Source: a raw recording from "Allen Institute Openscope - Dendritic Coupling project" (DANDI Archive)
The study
The authors image awake, head-fixed mice, free to run on a wheel, with a dual-beam two-photon mesoscope at two depths of visual cortex. They ask whether coupling between apical dendrites and cell bodies depends on how well visual input matches predictions. Mice were habituated to Gabor sequences and natural movies, whose patterns were violated in later sessions.

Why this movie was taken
It is one of many recordings, not chosen for its content, from a session including reversed playback. Male mouse 690226 (Cux2-CreERT2;Camk2a-tTA;Ai93), 163 days old, anteromedial visual area. GCaMP6f in layer 2/3 pyramidal neurons brightens when calcium rises with activity. Left: nominal 54 µm, aimed at apical dendrites (may include upper somata). Right: nominal 171 µm, aimed at cell bodies. A bright cell can ghost at the same spot in the other panel. Motion-corrected and denoised; 9.5 Hz, 3 raw frames averaged per frame (about 0.31 s), 160 frames, 0 to 50.11 s; contrast fixed separately per panel; scale not recorded. Stimuli, with 1 s blanks between: 'worms' forward then reversed 0.7-9.7 s; 'worms' forward 10.7-19.7 s; 'worms' reversed then forward 20.7-29.7 s; 'flower' reversed 30.7-39.7 s; 'Touch of Evil' forward then reversed 40.7-49.7 s. Mean running speed 0 cm/s throughout.

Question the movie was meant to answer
Which dendrites and cell bodies change brightness, when relative to the movies and their reversals, and do the two planes change together?

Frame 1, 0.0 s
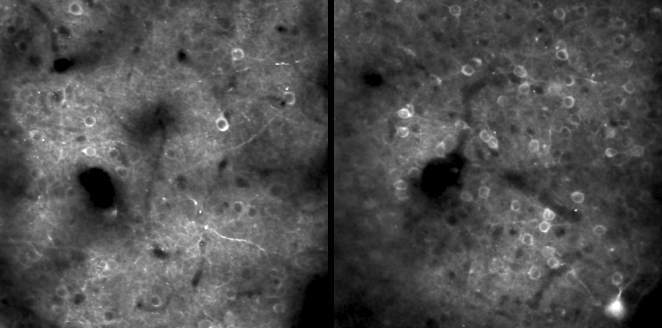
Layer 2/3 pyramidal neurons of area AM, a higher visual area, are at their pre-movie baseline here, since the first "worms" clip starts at 0.7 s and the mouse is not running. In these cells, feedforward visual input generally arrives on basal and proximal dendrites, while much feedback reaches the apical tufts near the pia. Spikes and dendritic events let in calcium, which GCaMP6f reports with a decay of several hundred milliseconds, so single spikes are not resolved. Reversing familiar clips keeps their images but breaks their expected order, probing whether tufts and somata then stay coupled.

The deep plane holds many somata seen as rings, because the sensor fills cytoplasm and is excluded from the nucleus. The shallow plane contains dense neuropil, thin dendrites and a bright branching process, but also ringed somata, so it reaches upper layer 2 and is not purely dendritic. Blood vessels carry no sensor and leave dark gaps in both planes.

Brightness differs between cells, but one frame cannot separate activity from expression. The intensely filled neuron beside a dark vessel in the deep plane, with processes rising from its soma, may be very active or may be overloaded with sensor, its nucleus included; its time course should help decide.

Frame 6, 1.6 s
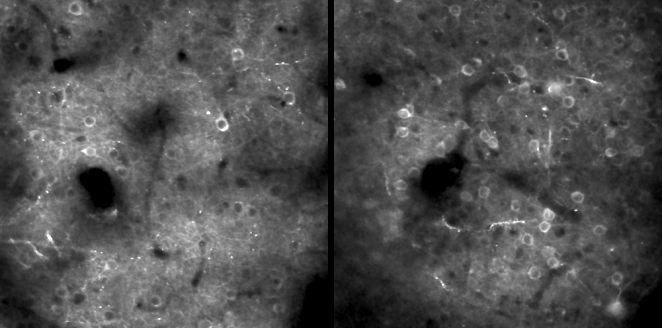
Soon after the first "worms" clip begins at 0.7 s, a new set of processes becomes active, while the pre-movie events die away. In the shallow plane, the branching dendrite peaks at about 0.3 s and has nearly vanished by 0.9 s, so its brightness was a calcium transient. The intensely filled deep neuron dims over the same interval and is much fainter by 1.6 s, which favours activity over sensor overload. Both events began before the clip, so it did not cause them; whether they belong to one cell is unknown.

By 1.3 s, several thin, beaded deep processes light up, strengthening by 1.6 s, as do branches at the shallow plane's edge. A blurred deep soma also brightens beside an active process, but most ringed somata barely change. The processes are probably dendrites filled by backpropagating spikes from somata outside the focal plane; local dendritic spikes could look the same. The timing fits a visual response, but one presentation cannot exclude spontaneous activity.

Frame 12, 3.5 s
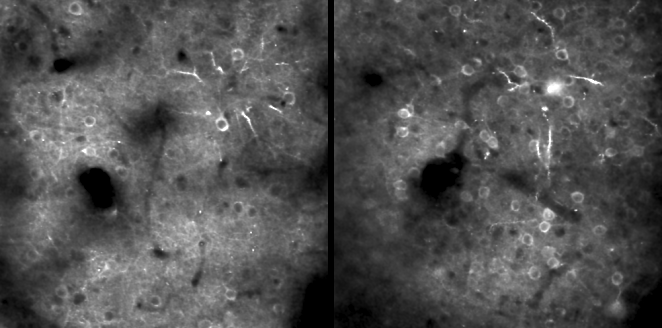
One neuron probably fires strongly about 2.8 s into the "worms" clip, and calcium rises throughout its arbor. The earlier processes fade from 1.6 to about 2.2 s, as GCaMP6f decay predicts. By 3.5 s the blurred deep soma brightens sharply, along with dendrites arranged around it. Above it, shallow branches radiate around the same lateral position. Their shapes differ from the deep ones, so they are not ghosts and are probably its apical tuft.

Most of these shallow branches stay near baseline until 3.5 s, then rise in the same averaged frame as the deep dendrites, so no order between tuft and soma is resolved. A forked shallow dendrite and some thin neighbours do brighten earlier, at 3.2 s, but without the rest of the tuft, so they may belong to another cell and are poor evidence that activity began in this tuft.

At 1.6 s the soma and its deep dendrites had already brightened, the dendrites by about half as much as now, while the overlying branches stayed dark. A weaker event therefore may not have invaded the tuft. The long horizontal deep process does not brighten again and probably belongs to another cell. Most ringed somata stay steady, although one deep soma brightens briefly at 2.5 s, consistent with sparse firing.

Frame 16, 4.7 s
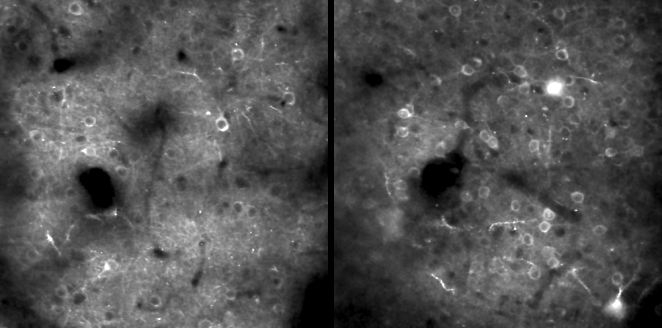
The first neuron's event peaks and decays while at least two new sites become active. Its deep dendrites and most overlying shallow branches both peak at 3.8 s and fade together through 4.7 s, which fits one cell's arbor. The forked shallow dendrite that brightened first does not follow them: it is still well above baseline at 4.7 s, when they have nearly cleared, so it probably belongs to a different cell. The first neuron's soma stays bright, probably because calcium clears more slowly from its larger volume or because it fires again; clipping at the display limit hides which.

At 4.7 s, within about one averaged frame, the neuron that was intensely filled at the start flares again with its rising processes, further supporting activity over sensor overload. In the same frame a blurred patch near the large deep vessel brightens, with the horizontal process, scattered deep dendrites and a forked shallow branch over them. The same set lit at 1.6 s, so they probably form a second neuron, with an out-of-focus soma and a tuft in the shallow plane.

Most ringed somata stay steady, although one near the first neuron brightens briefly at 4.1 s. No reversal has been shown to explain these events: they fall mid-clip.

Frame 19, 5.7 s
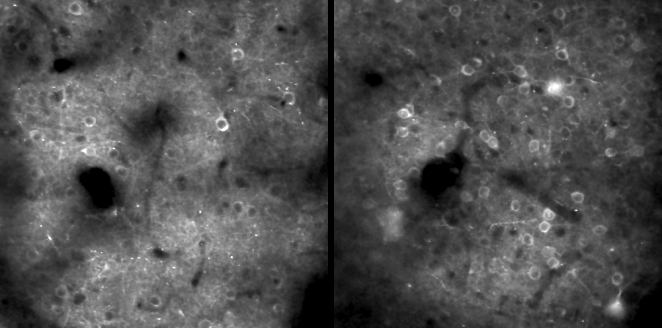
The dendritic calcium of the last burst clears in both planes, while somata hold theirs longer. Deep dendrites and shallow branches bright at 4.7 s fade largely together by 5.7 s, and the vessel-side neuron's rising processes dim ahead of its soma. The first neuron's soma finally drops below the display limit, so its calcium is now falling. The horizontal process fades more slowly than its neighbours, perhaps because its event was larger or lasted longer.

The blurred patch near the large deep vessel keeps brightening to about 5.4 s as nearby dendrites fade. A bulky, out-of-focus soma filling slowly could explain this, but so could a separate cell, so the proposed soma-to-tuft pairing remains uncertain.

In the shallow plane, a row of small puncta lights up from about 5.0 s, probably boutons along an active axon.

If the clip's halves are equal, it reverses near 5.2 s; no widespread response follows by 5.7 s. The puncta appear slightly before that point.

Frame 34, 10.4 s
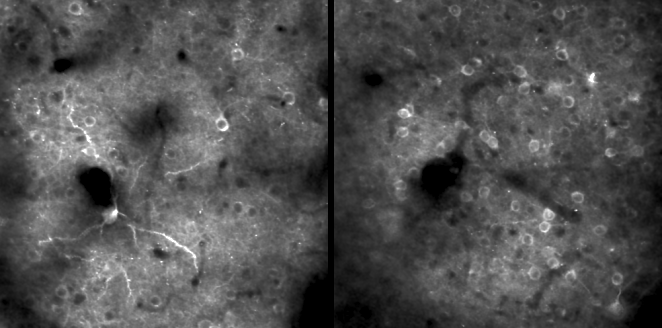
A superficial layer 2 neuron fires strongly around the end of the clip, and calcium fills both its soma and dendrites. Beside the large shallow vessel, its soma is dim at 9.5 s but bright by 10.4 s, with several dendrites radiating from it. Because soma and arbor share the plane, these branches are not the tuft of a deep-plane cell, and no matching shape in the deep plane suggests a ghost. More branches light up beyond the vessel; they may be this cell's own or belong to coactive neighbours. The timing, in the blank after 9.7 s, would suit an offset response, but one event could be spontaneous.

Before this, the vessel-side neuron and the patch neuron both decay until about 7.8 s, then flare together at 8.2 to 8.5 s. The horizontal process and the patch neuron's shallow forked branch brighten with them, repeating the grouping seen at 4.7 s and supporting a soma and tuft in different planes. Other cells fire singly: one deep soma near 7.2 s, another at 8.5 s, a third at 8.8 s, and a shallow soma from 8.5 to 9.5 s. The first neuron's soma decays slowly throughout. No population-wide response appears during the reversed half.

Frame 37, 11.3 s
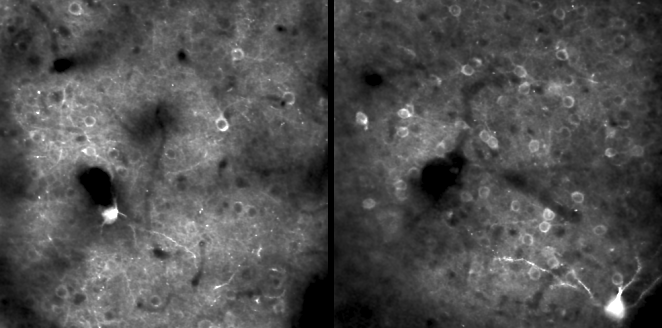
The layer 2 neuron's event peaks and clears as a deep neuron fires. The superficial cell's dendrites peak together at 10.7 s and fade strongly by 11.3 s, while its soma outlasts them. The branches beyond the vessel rise and fall in step with it, so most are probably its own, filled by backpropagating spikes. Its calcium was already high at 10.4 s, so the clip starting at 10.7 s did not trigger it.

By 11.0 s, calcium fills a deep soma and its dendrites, probably the vessel-side neuron again. Short shallow branches roughly above it appear from 11.0 to 11.3 s; their shapes do not match the deep arbor, so they may be its tuft rather than ghosts. The onsets are too close to order. Two more deep somata brighten at 11.3 s.

This could be an onset response, but if it is the same cell, it was dimming after the first clip began, arguing against a reliable one.

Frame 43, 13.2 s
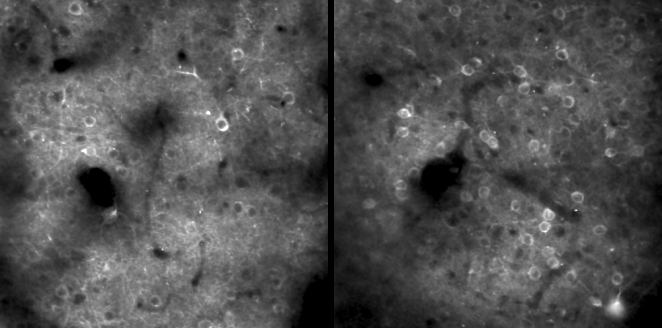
Calcium clears from both strongly active neurons while smaller, brief events pass through other cells. The deep vessel-side neuron's dendrites are nearly dark by 12.0 s, but its soma is still fading at 13.2 s, as is the layer 2 neuron's, repeating the slower somatic clearance.

Of the two other deep somata, one fades by 12.0 s and the other peaks near 11.7 s, then declines. A shallow branched dendrite above the large vessel peaks at 12.0 s and dims quickly. Its timing overlaps the second soma's event, but it is laterally offset, so calling it that cell's tuft would be a guess.

From 12.9 to 13.2 s, a short forked shallow dendrite lights up with no clear deep counterpart. A local dendritic event could do this, but so could backpropagation from a soma outside both planes.

These staggered events, 1 to 2.5 s into the clip, argue against a shared onset response. The first neuron's earlier event began 2.5 s into its clip, so whether it repeats is not yet testable.

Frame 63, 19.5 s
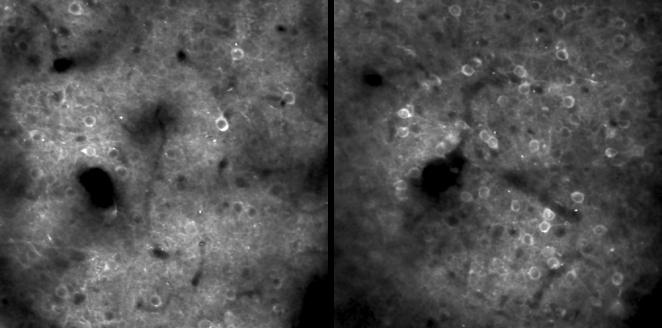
Activity stays sparse through the rest of the forward clip, with different cells active in turn. The forked shallow dendrite is still bright at 14.2 s but dark by 15.4 s. At 14.2 s, shallow edge branches and a blurred deep source beside the large vessel are also active; they are laterally separated, so probably different cells.

At 15.4 s, calcium fills a shallow soma and its short proximal dendrites, probably after a spike burst. The cell is a dim ring again by 16.4 s, so somatic clearance is not always slow; this burst was perhaps briefer. At 15.8 s the patch neuron fires a smaller event: its horizontal process, scattered deep dendrites and shallow branch light together, and its blurred soma peaks one averaged frame later and fades over 2 to 3 s. This repeated order fits an out-of-focus soma that clears slowly. The shallow edge branches then light strongly at 17.7 to 18.0 s with a beaded process nearer the vessel, without a matching deep arbor, and the blurred source beside the vessel brightens again at 18.9 s.

The vessel-side neuron declines to near baseline by 17.3 s, without repeating its flare from 4 s into the first clip, and the first neuron shows no comparable large, lasting event. If both clips began with the same forward images, neither response is reliable across presentations.

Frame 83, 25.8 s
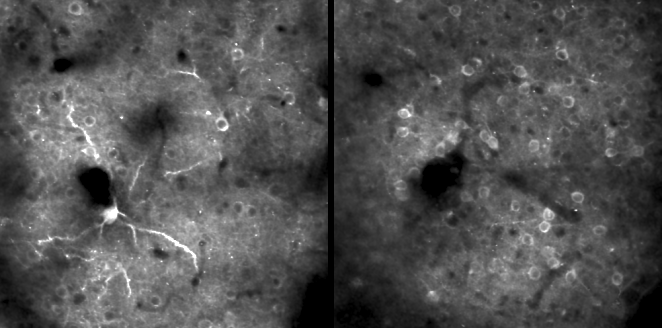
Three deep neurons fire together during reversed playback, and about 2 s later the layer 2 neuron fires its second strong burst. From 24.0 to 24.6 s, calcium fills two somata beside the large deep vessel and one near the tissue edge, each with short processes. Two rise in the same averaged frame and the third one frame later; all are largely dim by 24.9 s. No matching shallow branches light, so any tuft lay outside the plane or was not strongly invaded. The burst falls mid-way through the presumed reversed half, so the switch did not trigger it.

The layer 2 soma begins to brighten at 25.5 s and is intense by 25.8 s, along with branches beyond the vessel, as before, supporting their assignment to its arbor. The farthest, a forked dendrite, has lit before without this cell, so it is probably a neighbour's. The deep plane shows no matching arbor. If the clip's halves are equal, playback switched to forward near 25.2 s, and both large bursts followed the end of a reversed half; two events could be coincidence. A weaker somatic rise at 20.5 s, after a forward clip, suggests the cell is not selective for reversal.

In that 20.5 s blank, shallow puncta, probably boutons, and one deep soma also brighten. Near 22 s, two deep somata beside the large vessel brighten and then fade.

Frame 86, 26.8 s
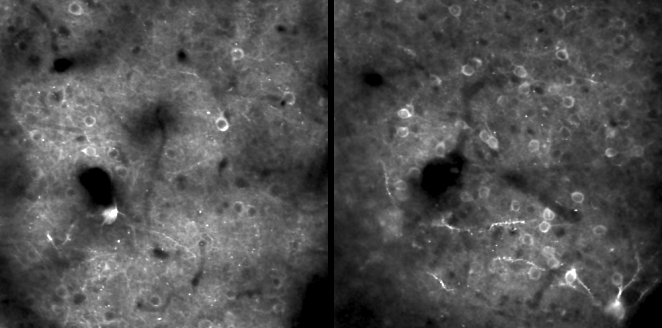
A burst passes from the superficial plane to a different group of deep neurons. The layer 2 cell's dendrites fade sharply by 26.5 s and are nearly lost by 26.8 s while its soma stays bright, so dendritic calcium again clears first and its whole arbor dims together.

One deep soma fills at 26.5 s. Within the next averaged frame, the vessel-side neuron at the tissue edge flares with its rising processes, and the patch neuron's arbor lights: the horizontal process, scattered beaded dendrites around the vessel and short shallow branches above them, with the blurred soma brightening more slowly. This is the patch neuron's fifth event, each with the same deep and shallow branches, which supports one cell whose soma and tuft are imaged in different planes. Its onsets in the two planes still cannot be ordered.

The vessel-side and patch neurons also flared within the same averaged frame at 4.7 s and about 8.2 s. Three coincidences suggest shared input or membership of one active group, though few events are available to judge.

If forward playback resumed near 25.2 s, this comes about 1.6 s later. The vessel-side cell's earlier flares came about 4 s and 7.5 s into the first clip and 0.3 s into the second, so its timing is not consistent.

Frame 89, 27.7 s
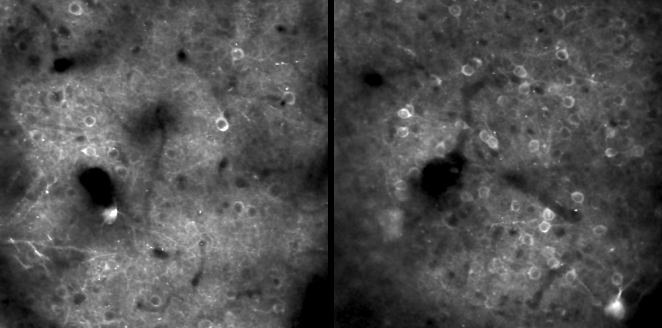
The deep burst ends as a separate group of superficial dendrites becomes active. The neuron at the tissue edge peaks near 27.1 s, then its processes fade by 27.7 s while its soma stays bright. The scattered beaded dendrites hold through 27.1 s and dim together by 27.4 s, which fits near-simultaneous spiking, or branches that share a parent cell.

The deep soma that filled at 26.5 s is already dimming at 27.1 s, yet the thin dendrite beside it is still bright. That dendrite runs toward the edge neuron and peaks with it, so it may belong to that cell. If not, this is an exception to slower somatic clearance.

In the shallow plane, the short branches fade, and at 27.4 s longer branches at the tissue edge light up, strengthening by 27.7 s. A row of puncta, probably boutons, also brightens far from them. The blurred deep patch near these branches rose earlier and does not flare again, so it does not share their timing. No matching deep arbor appears, so their soma may lie outside both planes.

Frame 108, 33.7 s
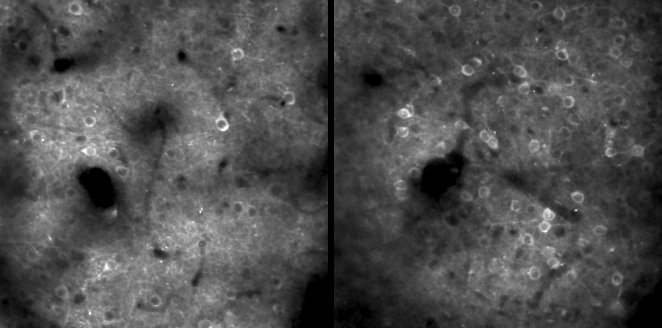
The earlier bursts clear, and several deep neurons then fire singly around the start of the "flower" clip. The superficial edge branches reach peak calcium at 28.1 to 28.4 s and are largely dark by 29.6 s, while the layer 2 soma decays to a dim residue by 30.9 s and the deep edge neuron fades over the same period. At 29.3 to 29.6 s, thin shallow branches and puncta beyond the large vessel light up and are gone by 30.9 s.

In the blank, a small deep cell and a line of deep beads brighten by 30.3 s. A deep soma beside the elongated vessel then begins to fill at 30.6 s, is intense by 30.9 s and is a ring again by 31.8 s, another fast somatic clearance. The beads rose before this soma, so they are probably not its dendrite and may be boutons. No matching shallow tuft appears. The rise straddles the 30.7 s onset, so the clip need not have caused it.

The layer 2 cell does not visibly burst around the 29.7 s offset, which weakens a general offset response. At 32.1 to 32.5 s, three separated deep somata fire briefly during reversed playback, and both planes are then mostly quiet to 33.7 s.

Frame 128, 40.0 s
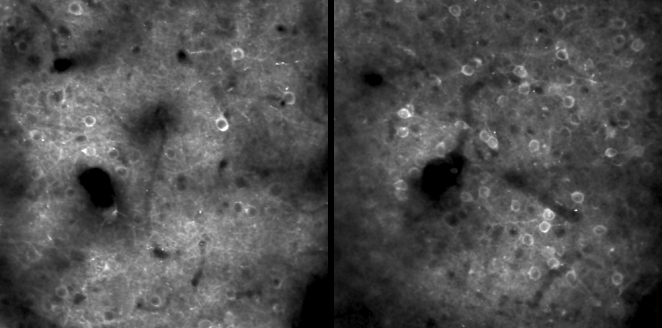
During the reversed "flower" clip, the patch neuron fires once more and activity then shifts mainly to the superficial plane. At 34.7 to 35.0 s its beaded horizontal process lights up beside two ringed somata that do not clearly rise. Its other deep dendrites, its shallow forked branch and, more weakly, its blurred soma brighten with it, so both planes change together; all are nearly dark by 35.9 s.

By 35.9 s, calcium fills forked shallow dendrites at the tissue edge and a separate beaded process nearer the large vessel. Both peak near 36.3 s and largely fade by 38 s. They also lit together earlier, so they may share a parent cell. With no similar deep event, its soma may lie outside both planes, or a local dendritic event could be responsible. Rows of puncta, probably boutons on active axons, appear at 37.5 to 37.8 s, after that peak, and mostly fade by 39.1 s. One blurred deep soma brightens abruptly at 38.5 s and fades within about 1 s, with no clear shallow partner.

The layer 2 neuron beside the vessel stays at baseline through the 39.7 s offset and is only barely brighter at 40.0 s.

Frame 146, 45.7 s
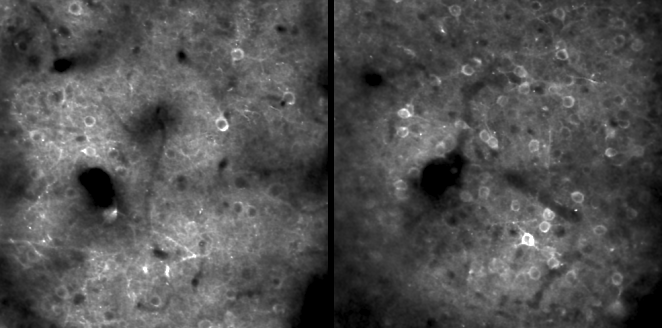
Calcium bursts pass one after another through superficial and deep neurons from the last blank into "Touch of Evil". The layer 2 neuron fires strongly again at 40.3 to 40.7 s with its dendrites lit, and is already fading at 41.0 s. The burst begins in the blank, so the new clip did not trigger it. All three of its large bursts now come within about 1 s of the end of reversed playback (the second only if halves are equal), but this one comes after "flower", so one shared worms image cannot explain them. Its weaker rise after a forward clip keeps a general offset response or coincidence possible.

One deep soma fills from 40.7 s and is intense at 41.0 s, then a ring by 41.9 s, as the edge neuron fills its soma and long dendrites; those dendrites clear by 42.9 s, before its soma.

Shallow edge branches and the beaded process near the vessel light twice, near 42.5 s and more strongly at 44.8 to 45.1 s. Their repeated joint timing supports one parent cell.

By 45.7 s, about 0.5 s after the presumed reversal, a deep soma fills beneath short shallow segments. They could be its tuft, but a thin branch lit with them follows the layer 2 dendrite's path, and the soma's event near 42.6 s had no visible shallow partner.

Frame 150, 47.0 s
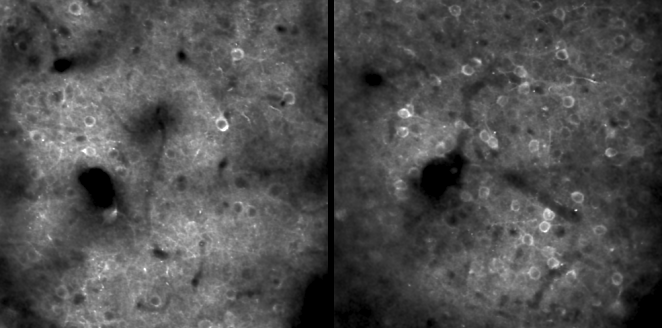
A deep neuron and the layer 2 neuron are briefly active together, and calcium then clears from both planes. The deep soma stays bright through 46.0 s and drops sharply by 46.3 s, another fast somatic clearance. In the shallow plane, two sources overlap. The soma beside the large shallow vessel rises to a peak at 46.0 s as its long thin dendrite lights, then declines, so that branch belongs to the layer 2 cell. Two short, thick segments instead peak at 45.7 s, are already halved at 46.0 s while the deep soma is still bright, and brighten weakly again at 46.6 s without it. They may be the deep cell's tuft, but this looser timing leaves the pairing uncertain, and they could belong to another neuron.

As this event fades, a different deep soma, one of an adjacent pair, brightens at 46.3 s and dims by 47.0 s. Brief shallow signals appear in one thin process at 46.0 s and in a short segment near the tissue edge at 46.3 s; neither has a clear deep partner. Activity again becomes sparse, so the presumed reversal near 45.2 s produced no sustained response across the population.

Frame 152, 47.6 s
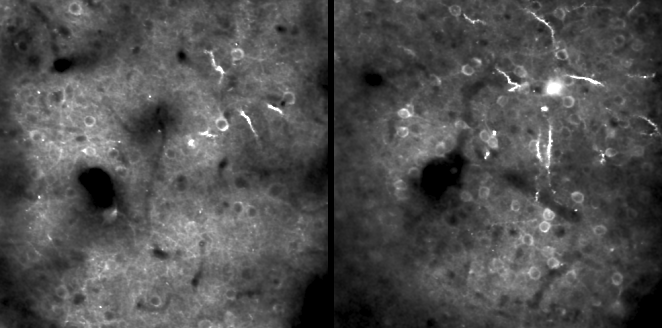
A deep neuron fires a strong burst, and calcium fills its arbor in both planes. Around a blurred deep soma, several dendrites radiate, with beaded branches farther out. The same dendrites lit at 3.5 s, so it is almost certainly the first neuron firing again. The shallow branches above it that rose and fell with its dendrites then now light up too. Their shapes differ from the deep ones, which supports a tuft rather than ghosts.

Dendrites in both planes and the soma all begin to rise at 47.3 s and intensify by 47.6 s, so neither tuft nor soma leads at this frame rate. The forked shallow dendrite that brightened first at 3.2 s stays dark throughout, so it is probably not part of this tuft and its earlier start says nothing about where the first burst began. Another cluster of short shallow segments, dark during the first burst, joins this one; it may be a branch invaded only now or a neighbour's dendrite.

Most other somata stay steady over 2 s after the presumed reversal, so this is strong soma-dendrite coupling in probably one cell, not a population response.

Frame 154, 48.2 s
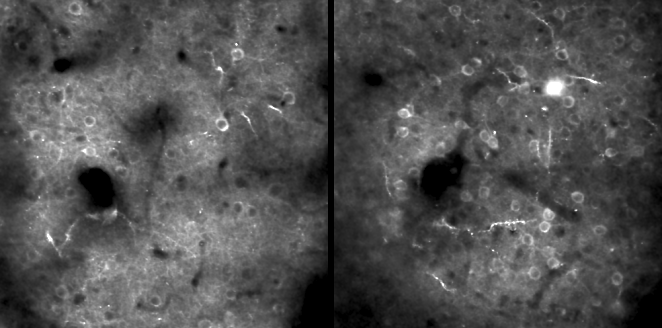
The first neuron's burst ends as the patch neuron fires again. The first neuron's deep dendrites and overlying shallow branches stay bright through 47.9 s, then drop sharply together by 48.2 s, supporting one shared arbor. Its soma stays at the display limit, so dendritic calcium again clears first, though renewed somatic spiking cannot be excluded.

Within that last averaged frame, calcium fills the beaded horizontal deep process and thinner deep dendrites on other sides of the vessel, while the blurred patch among them starts to brighten. This is the same set that lit in the first clip and in five later or intervening events up to 35.0 s, which fits spikes backpropagating through one arbor whose soma is out of focus. The forked shallow branches below the large shallow vessel appear with them, as in those earlier events, so they are probably this cell's tuft. One segment leads toward the layer 2 soma at the vessel edge, but that soma is only beginning to rise, so it is an unlikely source.

This switch comes mid-way through the presumed reversed half, with most somata steady.

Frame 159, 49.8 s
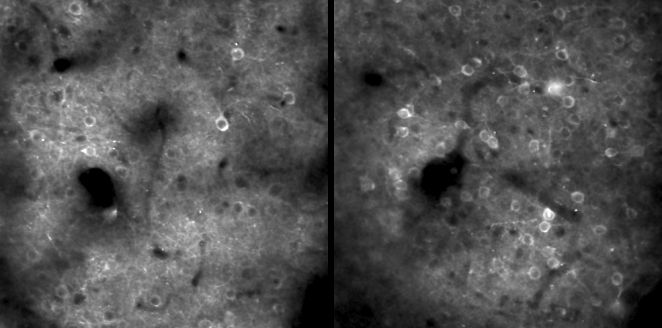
The patch neuron's event ends while the layer 2 neuron fires slightly later, so the activity around the vessels came from at least two cells. The beaded deep process and its scattered companions stay bright through 48.5 s, then mostly clear together by 48.8 s. The blurred patch among them brightens further at 48.5 s, after the dendrites, as an out-of-focus soma would.

The shallow forked branches roughly above that patch peak with the deep dendrites and fade over the next two averaged frames, fitting a tuft. At 48.5 s the layer 2 soma at the shallow vessel edge brightens too. Its long dendrite on the other side fills with it, along the path lit in its earlier bursts, and its soma stays bright at 48.8 s after the deep arbor has cleared. This mid-clip event, smaller than its three large bursts, shows that the cell does not fire only around stimulus ends.

The first neuron's soma finally declines after 48.8 s, long after its dendrites. By 49.8 s, one soma of the adjacent deep pair brightens as another blurred deep patch appears, too near the 49.7 s offset to assign a cause.

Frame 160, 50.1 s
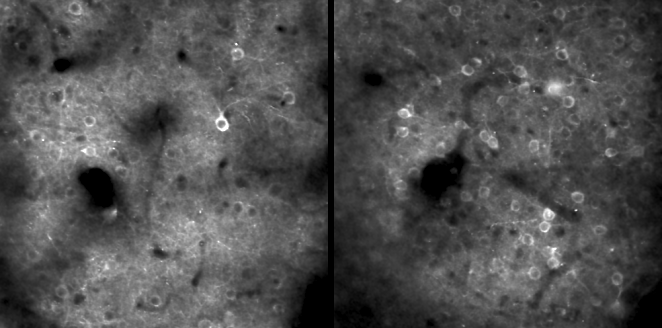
A superficial pyramidal neuron fires as the last clip gives way to the blank, and calcium fills its soma and dendrites together. Its soma was already bright at 49.8 s. By 50.1 s it is brighter, as are the thick process leaving its top and a long branch extending toward a neighbouring soma that stays steady. This fits backpropagating spikes. Nothing matching appears in the deep plane, so it is probably neither a ghost nor a deep cell's tuft. Its rise straddles the 49.7 s offset, so the cause cannot be assigned.

Beside the large deep vessel, a diffuse patch and adjacent tissue dim sharply together. That is fast for GCaMP6f decay, so a small axial shift could contribute. One small deep cell brightens, while the first neuron's soma stays bright.

Overall, activity was sparse and staggered. Several probable soma–tuft pairs rose or fell together, but no population-wide reversal response appeared.

